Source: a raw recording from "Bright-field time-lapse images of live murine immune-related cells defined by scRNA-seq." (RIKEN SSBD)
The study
Single live mouse cells were filmed without labels, then isolated by an automated cell picker and profiled by single-cell RNA sequencing, which assigned each cell its type. One set covers three cell lines (T cell, leukemia, hematopoietic progenitor), apparently imaged as a mixture (inferred from the file name); another covers primary blood CD4+ T, CD8+ T and B cells.

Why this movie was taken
It is one of many similar recordings, collected to pair the bright-field appearance of individual cells with a sequencing-defined type. This cell was assigned to the T cell line. Greyscale transmitted light, Nikon Ti2-E inverted microscope, 20x objective, one focal plane; brightness is optical contrast and depends on focus, not a reporter. 30 frames, 1 min apart, 0 to 29 min. The field is a 32 x 32 µm crop, enlarged 4x from 100 x 100 pixels (0.08 µm per pixel as shown), so fine detail is limited. Contrast is fixed; no frames were dropped or averaged. The crop appears re-centred on the cell each frame (inferred), so travel cannot be measured. No treatment or control is recorded; medium, temperature and substrate are unknown.

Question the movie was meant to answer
What do the shape, outline and internal texture of a single T-line cell look like over 29 min, and do they change?

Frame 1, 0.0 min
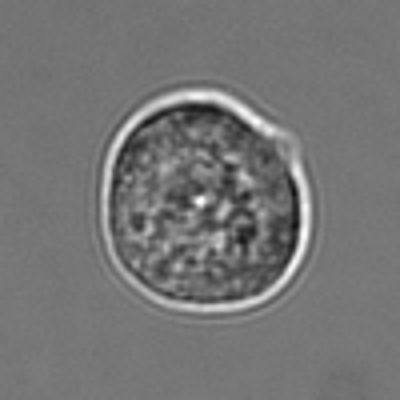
This is a single mouse T-line cell, assigned by sequencing, filmed without labels. Contrast comes from refractive index and focus, so the outline traces the plasma membrane and the actin cortex beneath it, while the grain inside reflects nucleus, mitochondria, vesicles and other organelles that cannot be told apart here. In lymphocytes generally, myosin pulling on cortical actin keeps an unattached cell round. Local actin polymerisation pushes out ruffles or pseudopods, and where the cortex weakens or detaches, internal pressure inflates a bleb. The recording asks how much of this surface and internal activity one cell shows over 29 min.

The cell now looks intact and mostly rounded, with a continuous sharp edge and no sign of spreading or a cleavage furrow. At about 17 µm across, it is far larger than a resting blood T cell (roughly 6–8 µm in other work). It also exceeds three other T-line cells recorded in the same project (about 12.5–14.5 µm), so belonging to a growing line explains only part of its size; it may be late in its cell cycle. Its cortex is not uniform: at one shoulder a small, pale protrusion about 2 µm wide rises beside a flattened stretch of membrane. This is probably a small bleb or the start of a ruffle, and one frame cannot separate them. The densely granular interior shows no clear nuclear boundary, and the bright central spot could be a refractile granule or a focusing effect.

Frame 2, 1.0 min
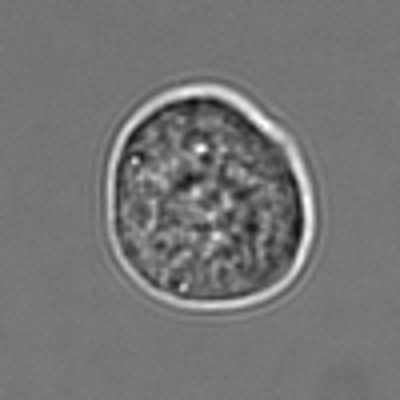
The cell has smoothed out the small protrusion on its shoulder within one minute, so this surface is being actively remodelled. The pale bump has merged into a continuous edge, leaving a blunt corner beside the still-flattened stretch. Either the protrusion was pulled back, or cytoplasm filled in beneath it. In other cells, a bleb ends when actin and myosin reassemble under its membrane and draw it in. A small ruffle collapsing would look the same at this sampling, so the choice stays open. The rest of the cortex changed little, with the body slightly more tapered toward the upper pole.

The interior rearranged more than the outline. The central bright spot is gone from its place, and refractile points now sit about 4 µm away toward the upper pole and near the cortex on two other sides. That speaks against a fixed lens effect at the cell centre. Organelle transport, rotation of the cell or a focus shift could each explain it, and individual granules cannot be matched across one-minute gaps.

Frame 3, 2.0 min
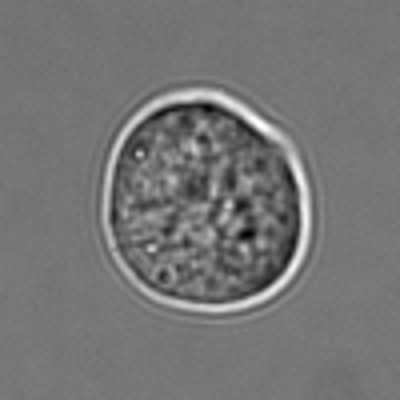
The cell holds its overall shape while its contents keep rearranging, so cortex and interior are behaving differently. The flattened stretch and blunt corner on the shoulder persist, and no new protrusion has formed. This flat region has now outlasted the small bump beside it, which suggests a locally stable stretch of cortex, probably one where actomyosin tension differs from the rest of the surface.

Inside, the bright point toward the upper pole has gone, dark-and-bright granules now stand out on the shoulder side of the centre, and the refractile point near the lower cortex is no longer there. A point near the opposite flank remains within about 1 µm of its earlier place and may be the same granule. With the shoulder fixed in orientation, rolling of the whole cell becomes less likely. Organelles moving through the thin focal plane, by motor transport or cytoplasmic stirring, fit better. The similar edge argues against a large focus shift, but a small one remains possible.

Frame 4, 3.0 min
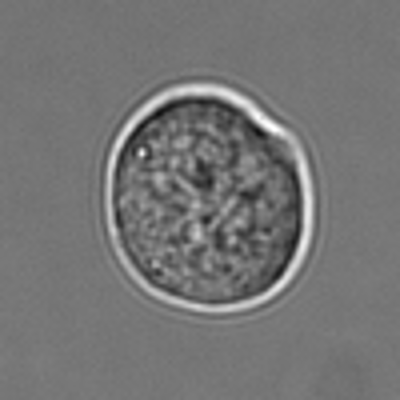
The cell has begun pushing its surface out again at the shoulder, where the blunt corner now swells into a low bulge and the flat stretch beside it has become a shallow notch. The bulge is about 4 µm long at its base. It encloses smooth, granule-poor cytoplasm, and a faint dark band across that base continues the line of the neighbouring cell edge. This favours a bleb, in which membrane lifts off the cortex and fluid cytoplasm flows in ahead of the organelles, with the band perhaps marking the old cortex. An actin-filled pseudopod can also exclude organelles, so it remains possible. The notch weakens my earlier idea of a stable flat cortex: this region is a recurrent site of remodelling.

Elsewhere the outline barely changes. Most of the internal grain has rearranged, but the bright granule near the opposite upper cortex has stayed within about 0.5 µm. It is probably the same granule, held or confined there, which argues further against whole-cell rolling.

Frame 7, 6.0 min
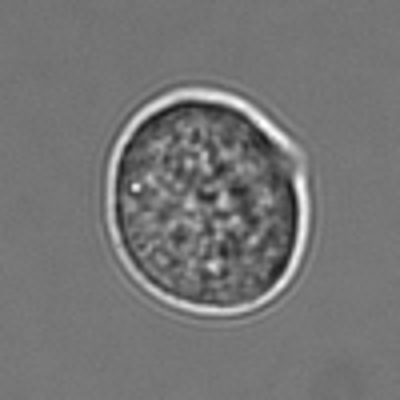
The cell is reshaping its shoulder protrusion: the broad bulge narrows by 4–5 min into a small, pale, pointed tip that stands slightly farther out than the bulge did, and the notch beside it fills out into a straight edge. By 6 min the tip has sunk to a pale corner, about 1 µm along the cortex from the centre of the 3 min bulge. The cell has probably pushed out once more and then begun to pull back, leaving a residual tip. In other cells a single bleb expands in about 10–30 s and retracts within a minute or two (PMC4632591), so activity lasting this long at one site fits repeated blebbing or an actin-supported projection better than one simple bleb. The tip's faint edge suggests it is thin or partly out of focus.

The bright flank granule now lies nearly 3 µm toward the lower pole. It is not clearly visible at 5 min, so its identity is uncertain, but my earlier idea that it was held in place is weakened. It and the corner shifted in opposite angular directions, which still argues against the cell rolling in-plane.

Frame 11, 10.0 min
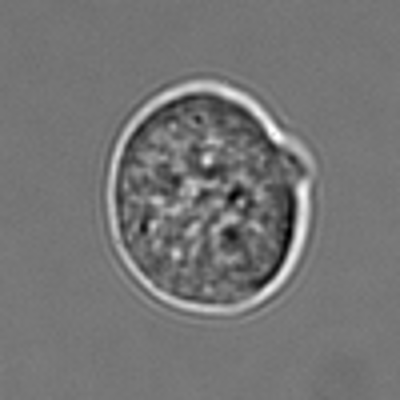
The cell is pushing out its shoulder again, at the site that bulged at 3 min. At 7–8 min the residual corner was a blunt, continuous edge. It then swelled, and by 10 min it is a distinct knob about 4 µm across its base and just over 1 µm high, set off by a sharp notch on its upper side. With the rest of the outline nearly steady, this points to a persistent local difference in the cortex, probably weaker attachment or repeated actin assembly. Slow growth over about 2 min fits an actin-supported projection somewhat better than a typical bleb, which in other cells inflates in under a minute. A small dark patch lies inside the knob and no clear old-cortex band crosses its base, so the case for a bleb at 3 min gains no support here.

Inside, the bright flank granule fades by 7 min and is not recognisable afterwards. Dark, pale-rimmed bodies, perhaps vesicles or lipid droplets, appear near that flank at 8–9 min, consistent with organelles passing through focus.

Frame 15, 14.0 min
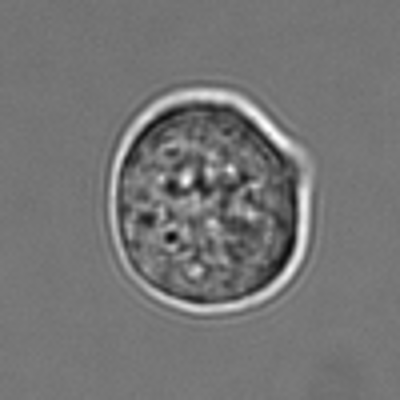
The cell is cycling one patch of its shoulder in and out. It draws in most of the 10 min knob by 11 min, leaving a smooth, blunt corner at 12 min. At 13 min it pushes out a fresh, notched knob at the same site, about 1 µm high. By 14 min the knob's notches have shallowed and its rim is paler, but it still stands out nearly as far, so this second knob is reshaped rather than withdrawn. The first withdrawal and the regrowth each take about a minute, and the second knob looks smooth and granule-poor. This weakens my earlier lean toward an actin-supported projection, and repeated blebbing, with actomyosin rebuilding to retract each bleb, now fits at least as well. Ruffling remains possible.

The cortex between shoulder and upper pole has straightened over about 6 µm, and the body is slightly shorter, perhaps from local contraction, although a small focus change could contribute.

Inside, refractile material recurs just on the upper-pole side of the centre, appearing elongated at 13 min and rounder at 14 min. It is probably a loosely confined organelle cluster moving through focus, though its identity is unknown.

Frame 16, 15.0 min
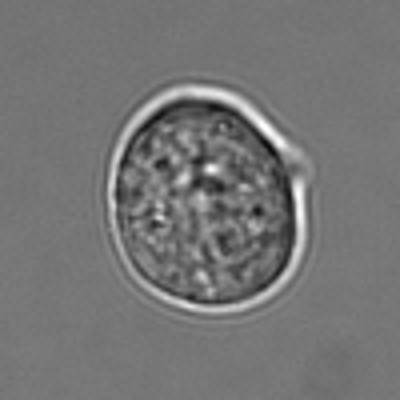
The cell is keeping its shoulder patch active: the blunt, pale corner of 14 min is now a more sharply set-off, faint knob about 3.5 µm across its base and just over 1 µm high, with a clear notch on its lower side. The main body's dark inner edge now runs more nearly unbroken beneath it, whereas at 14 min it was interrupted at the corner. The cell has therefore probably separated this pocket further from its granular body, either by rebuilding cortex across the base or by drawing the body edge inward beneath it. A pale, granule-poor pocket outside a continuous boundary favours a bleb, more clearly than the faint band at 3 min did. A thin ruffle lying partly out of focus could look similar.

The cortex on both sides of the knob stays fairly straight, giving the body a slight taper. Inside, the refractile cluster persists on the upper-pole side of the centre but regroups from several points into one dominant spot, supporting loose confinement. The dark bodies nearer the flanks cannot be matched between frames.

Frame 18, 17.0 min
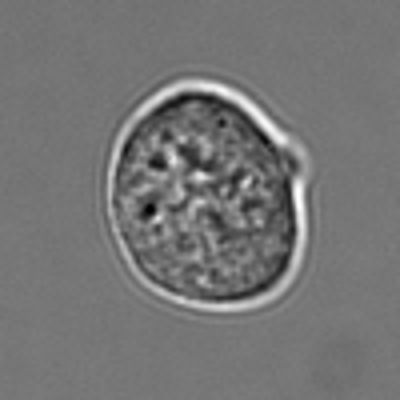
The cell is maintaining its shoulder knob rather than retracting it: over 2 min the faint pocket stays at the same site and gains a clearer rim, about 3.5 µm across its base and 1 µm high. A dark patch now lies inside it, and the body's inner edge fades beneath it. This weakens my 15 min suggestion that a boundary separated the pocket from the granular body. Cytoplasm or a small organelle may have entered, or the knob may simply be better focused. An ageing bleb regaining cortex and an actin-supported projection both remain possible.

The upper pole becomes slightly more tapered, perhaps from changing cortical tension.

Inside, three dark bodies remain near their earlier places, so some matching now seems possible. One on the opposite flank darkens and ends about 1.3 µm closer to the upper pole. Near that pole, a tiny pale-centred body becomes a dark dot, probably by crossing focus. The central refractile cluster scatters and re-forms, supporting local, confined stirring.

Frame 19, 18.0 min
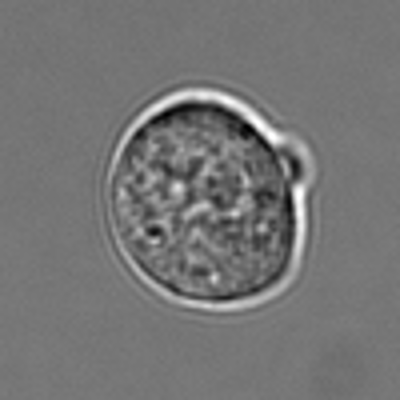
The cell is enlarging its shoulder knob further, from just over 1 µm to about 1.6 µm high, on a base that widens to between 4 and 5 µm. The knob now has a rounded rim and a dark interior, while a pale arc and the body's dark inner edge run beneath it. This restores support for a boundary across the base, which I had weakened at 17 min, and favours a bleb growing outside old or rebuilt cortex. The dark interior may be optical contrast from the knob's own curved edge, rather than an organelle that entered. The edge of the opposite flank thins and dims in the same minute, so a tilt of the cell or a focus shift probably exaggerates the change. A thick actin-supported projection remains possible.

The upper pole becomes rounder and the body about 0.7 µm shorter. Cortical contraction could be driving cytoplasm into the knob, though the same tilt or focus change could contribute.

Inside, the dark flank body, probably the same one, lies almost 2 µm closer to the lower pole, reversing its earlier drift. That suggests back-and-forth stirring rather than steady transport.

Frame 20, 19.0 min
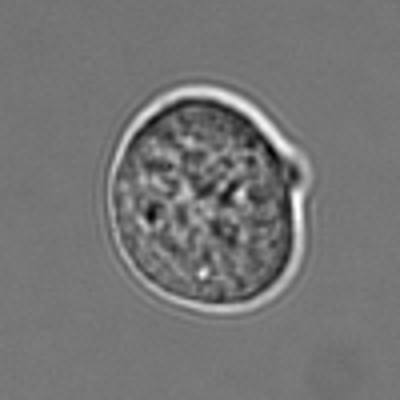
The cell is drawing its shoulder knob back in. The knob falls from about 1.6 µm to about 1 µm high, and its base narrows to about 3.5 µm. Its upper notch smooths into the straight shoulder cortex while the lower notch stays sharp, so retraction is uneven. The pale arc and dark boundary beneath it fade, perhaps as the pocket rejoins the body. Growth followed by withdrawal within about a minute fits a bleb recovering contractile cortex, although a collapsing ruffle remains possible.

The body lengthens again by about 0.5 µm, reversing most of its recent shortening. Cytoplasm may be returning from the knob, or cortical tension easing, but refocusing could contribute.

Inside, the dark flank body, probably the same one, moves back about 1.3 µm toward the upper pole, supporting back-and-forth stirring. It, a bright granule near the lower pole, the knob and the rest of the outline all shift in the same angular direction, the outline by about 5°, so slight cell rotation probably contributes. The unequal angles and the rearranged centre still require internal motion or movement through focus.

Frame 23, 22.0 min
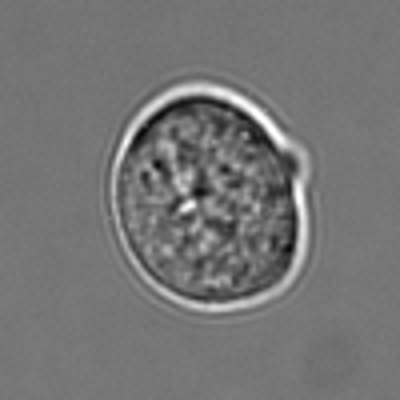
The cell runs its shoulder patch through another partial in-and-out cycle. The knob sinks over 20–21 min to a low, pale swelling over an almost unbroken body edge, then by 22 min is a notched knob again, about 3.5 µm across and 1 µm high. Slow withdrawal followed by regrowth within a minute fits repeated blebbing, with contractile cortex probably rebuilt and then breached or detached again. A ruffle or slight refocusing of one persistent knob is not excluded. The rest of the cortex holds its gently tapered shape.

Inside, a bright spot and its dark neighbour stay within roughly 0.5 µm near the centre from 20 to 22 min. This is probably one tethered or crowded organelle cluster, although its identity is unknown. The dark flank body moves about 2 µm toward the upper pole by 20 min, and similar bodies lie farther that way at 22 min, while the lower-pole granule fades almost in place. The knob and the rest of the outline swing about 3–10° further in the 19 min direction by 20 min and then back together by 22 min, so the cell is probably rocking slightly in-plane while its contents also move independently.

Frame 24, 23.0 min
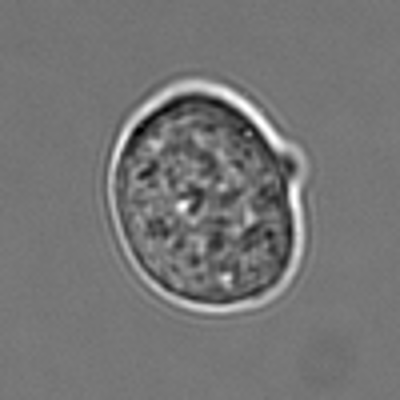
The cell is pushing its shoulder knob out a little more distinctly. The knob stays about 3.5 µm across and just over 1 µm high, but the notches on both its sides deepen, so it stands off the body more clearly. The body edge beneath it remains faint, no darker than at 22 min and much weaker than under the low swelling of 20–21 min, so this frame does not show the pocket being sealed off. The dark patch inside the knob is more compact, probably edge contrast or a little granular cytoplasm. A fuller, notched outline with an open base fits a bleb still connected to the body, and an actin-supported projection remains possible.

The cortex opposite the knob, beside the upper pole, flattens, leaving that pole more tapered. Contractile tension has probably shifted locally, with little change in overall size.

Inside, the central bright spot stays within about 0.5 µm for a third minute while its dark neighbour becomes curved, supporting a confined cluster that still reorganises. A tiny refractile point near the upper shoulder cortex also holds its place. The two dark flank bodies give way to one elongated body, through overlap or movement out of focus; fusion cannot be claimed.

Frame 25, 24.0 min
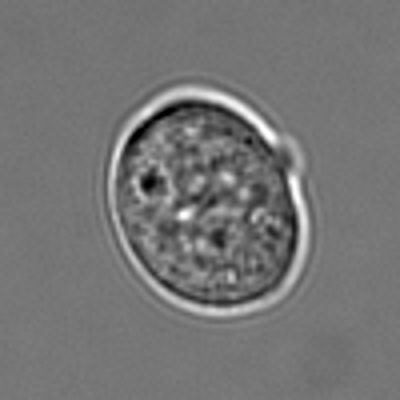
The cell is keeping its shoulder knob out while turning slightly in-plane. The knob and the rest of the outline swing the same way, by roughly 6–9°, so the knob's new position probably reflects the whole cell rocking rather than a protrusion travelling along the cortex. The knob keeps its size, but its rim fades and its dark interior patch turns even grey. The body edge beneath it stays faint, as at 23 min, so cortex being rebuilt or breached across the base cannot be read from this minute, and the knob drifting slightly out of focus would explain the change. The cortex opposite, beside the upper pole, stays flattened, perhaps under sustained tension.

Inside, the central bright spot keeps its place relative to the body for a fourth minute while its dark neighbour straightens and separates, still fitting a confined cluster. The elongated flank body becomes a compact dark one inside a pale ring about 3 µm wide, probably a vesicle or droplet tilting or crossing focus. The tiny refractile point near the shoulder cortex turns dark almost in place, which suggests axial movement rather than transport.

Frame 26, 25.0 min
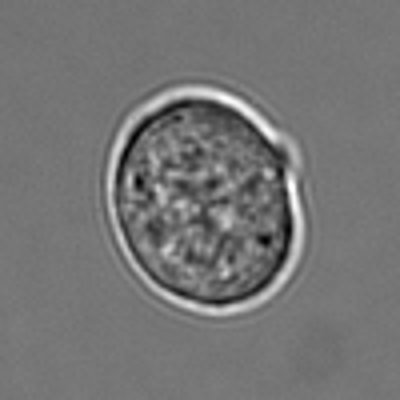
The cell is drawing its shoulder knob part of the way back. The knob drops slightly, its upper notch blends into the straight cortex above, and its base stays about 3–3.5 µm wide with the lower notch still sharp. This repeats the uneven withdrawal of 19 min, so contractile cortex is probably recovering faster on the upper-pole side. The dark patch at the base now merges with the body edge, so whether cortex separates the knob from the body remains unclear.

The cortex opposite, beside the upper pole, rounds out again, so the sustained tension I suggested at 24 min was short-lived or partly a focus effect.

Inside, the confined central cluster loses its bright spot after four minutes. The dark flank body shrinks, loses its pale ring and lies nearly 1 µm closer to the cortex, while another darkens on the shoulder side. The lower-pole granule stays within about 0.5 µm. Such mixed behaviour fits independent organelle movement through focus, though a small focus shift may add to it.

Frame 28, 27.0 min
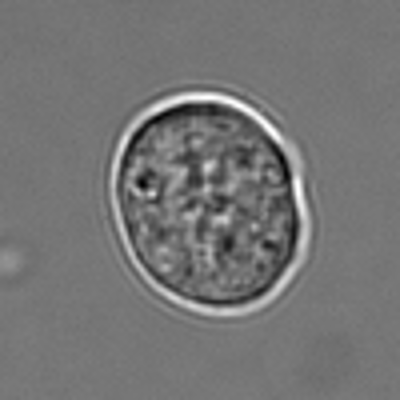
The cell takes its shoulder knob most of the way back over 2 min, continuing the withdrawal of 25 min. By 26 min the knob is a low, pale swelling over a nearly continuous dark body edge. By 27 min only a faint, smooth rise of about the same width remains, above a shallow dip in the cortex. The dark body edge runs unbroken beneath it, so the granular body is again smoothly bounded. This fits a bleb drawn in by rebuilt actomyosin cortex, though a collapsing ruffle or a projection leaving focus could look similar. The upper pole is rounder and the body about 0.5 µm shorter, perhaps from slight contraction or refocusing.

Inside, the cell forms a dark central streak about 3 µm long beside a bright spot at 26 min, but this arrangement is gone by 27 min. Dark bodies on both flanks weaken at 26 min, then reappear near their 25 min places. If they are the same bodies, they are probably bobbing through focus rather than travelling far.

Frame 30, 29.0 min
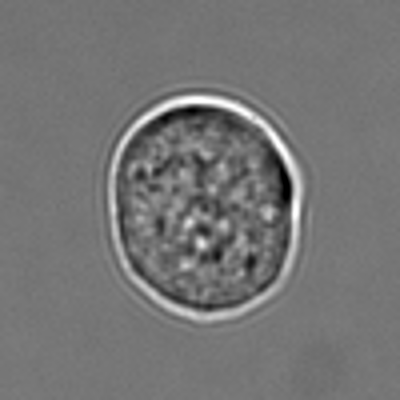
The cell finishes taking in its shoulder knob, and it probably also turns slightly in-plane. At 28 min the knob is still a low, pale swelling over an unbroken dark body edge. By 29 min the cell has a single continuous edge with a blunt corner there, the dip below is filled, and a dark crescent about 3 µm long lies inside. This fits contractile cortex absorbing a bleb, although the crescent could be dense cortex, granule-poor cytoplasm or edge optics, and a slight roll carrying the patch out of the focal plane would also remove the pale rim.

From 28 to 29 min, the corner, two dark bodies near the lower shoulder and the rest of the outline all turn the same way. The outline turns by about 8–10° and the corner by about 11°, while the dark bodies turn by about 6° and 17°. This resembles the rocking seen at 19–24 min. The dark flank body, if the same one, turns by only about 6°, and the bright central granules regroup, so internal movement continues as well.

Over 29 min, this T-line cell stays rounded and unspread, with one persistently active cortical patch and a constantly rearranging interior.

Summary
This T-line cell is probably held round by its contractile cortex, but one shoulder patch gives way again and again. The rim there is paler than its neighbours in every frame from 0 to 28 min. The patch starts as a small protrusion (0 min), smooths (1–2 min), bulges slightly (3 min), forms a small tip (4–5 min) and sinks to a corner (6–8 min). It swells into a knob by 10 min (about 1.2 µm high) and is mostly drawn in at 11–12 min. From 13 min a knob persists and pulses. It is tallest at 18 min (about 1.6 µm, partly perhaps from tilt or focus), low at 21 min, distinct again at 22–25 min, sinking by 26–28 min and gone into a blunt corner at 29 min.

Pressure-driven blebbing, with actomyosin rebuilding under the membrane to retract each bleb, is the likeliest mechanism. The knob's usually smooth contents and its withdrawals within about a minute support this; in other cells a bleb expands in 10–30 s and retracts in 1–2 min (PMC4632591). The knob's persistence for some 15 min is long for a single bleb, so it needs repeated blebbing at one site, or a ruffle or actin-supported projection.

The body, meanwhile, stays unspread. It narrows by about 1 µm and does not widen again, with a projected area about 7% smaller by the end. Its organelles rearrange every minute, with a few briefly confined.

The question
The movie answers this partly. The cell is a roughly 15–18 µm rounded body with a continuous edge and a densely granular interior that shows no clear nuclear boundary. Its overall shape changes little: it is nearly round at 0 min, most elongated at 23–24 min, and slightly shorter but still narrower than at the start by 29 min. Its outline changes repeatedly, but mainly at one patch. Its texture changes in every frame: a weak resemblance survives one minute (correlation about 0.24) and none is left by 8–12 min.

One cell cannot show whether these features mark the T line. Three other T-line cells from the same project are smaller (about 12.5–14.5 µm) and reshape at several sites, so the large size and single active patch are probably particular to this cell. One focal plane and one-minute sampling also leave the protrusion's mechanism and the organelles' identities unresolved.

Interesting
1. One patch stays active for nearly the whole movie, while its position swings by roughly 20°. In several minutes (19–22, 24 and 29 min) the rest of the outline turns the same way by about 3–10°, so part of the shift is probably the whole cell rocking. Over the whole movie this link is moderate and weakens when more of the neighbouring cortex is left out, and the interior does not clearly follow. The patch could be a lasting weak spot in membrane–cortex attachment, or an early rear pole (uropod-like). I am confident about the recurrence but not the cause. Test: image labelled actin, myosin and ezrin/moesin, and inhibit ROCK or myosin.

2. The dark boundary under the patch is strongest when the knob is low (20–21 and 27–28 min) and weaker when it stands out (17–19 and 22–25 min), and a dark crescent remains at 29 min. This may be cortex rebuilt as a bleb retracts. Confidence is low, since focus or the knob's own geometry could mimic it and the link is absent before 15 min. Test: fast z-stacks with membrane and actin markers.

3. Some organelles hold near one place for minutes while others shift back and forth. The central bright spot stays at 20–24 min, and a similar spot reappears near that place at 26 and 28 min. This suggests local tethering, or bobbing through focus, within a stirred cytoplasm. Confidence is moderate. Test: label mitochondria, lysosomes and lipid droplets, film every second in 3D, and depolymerise microtubules or deplete ATP.

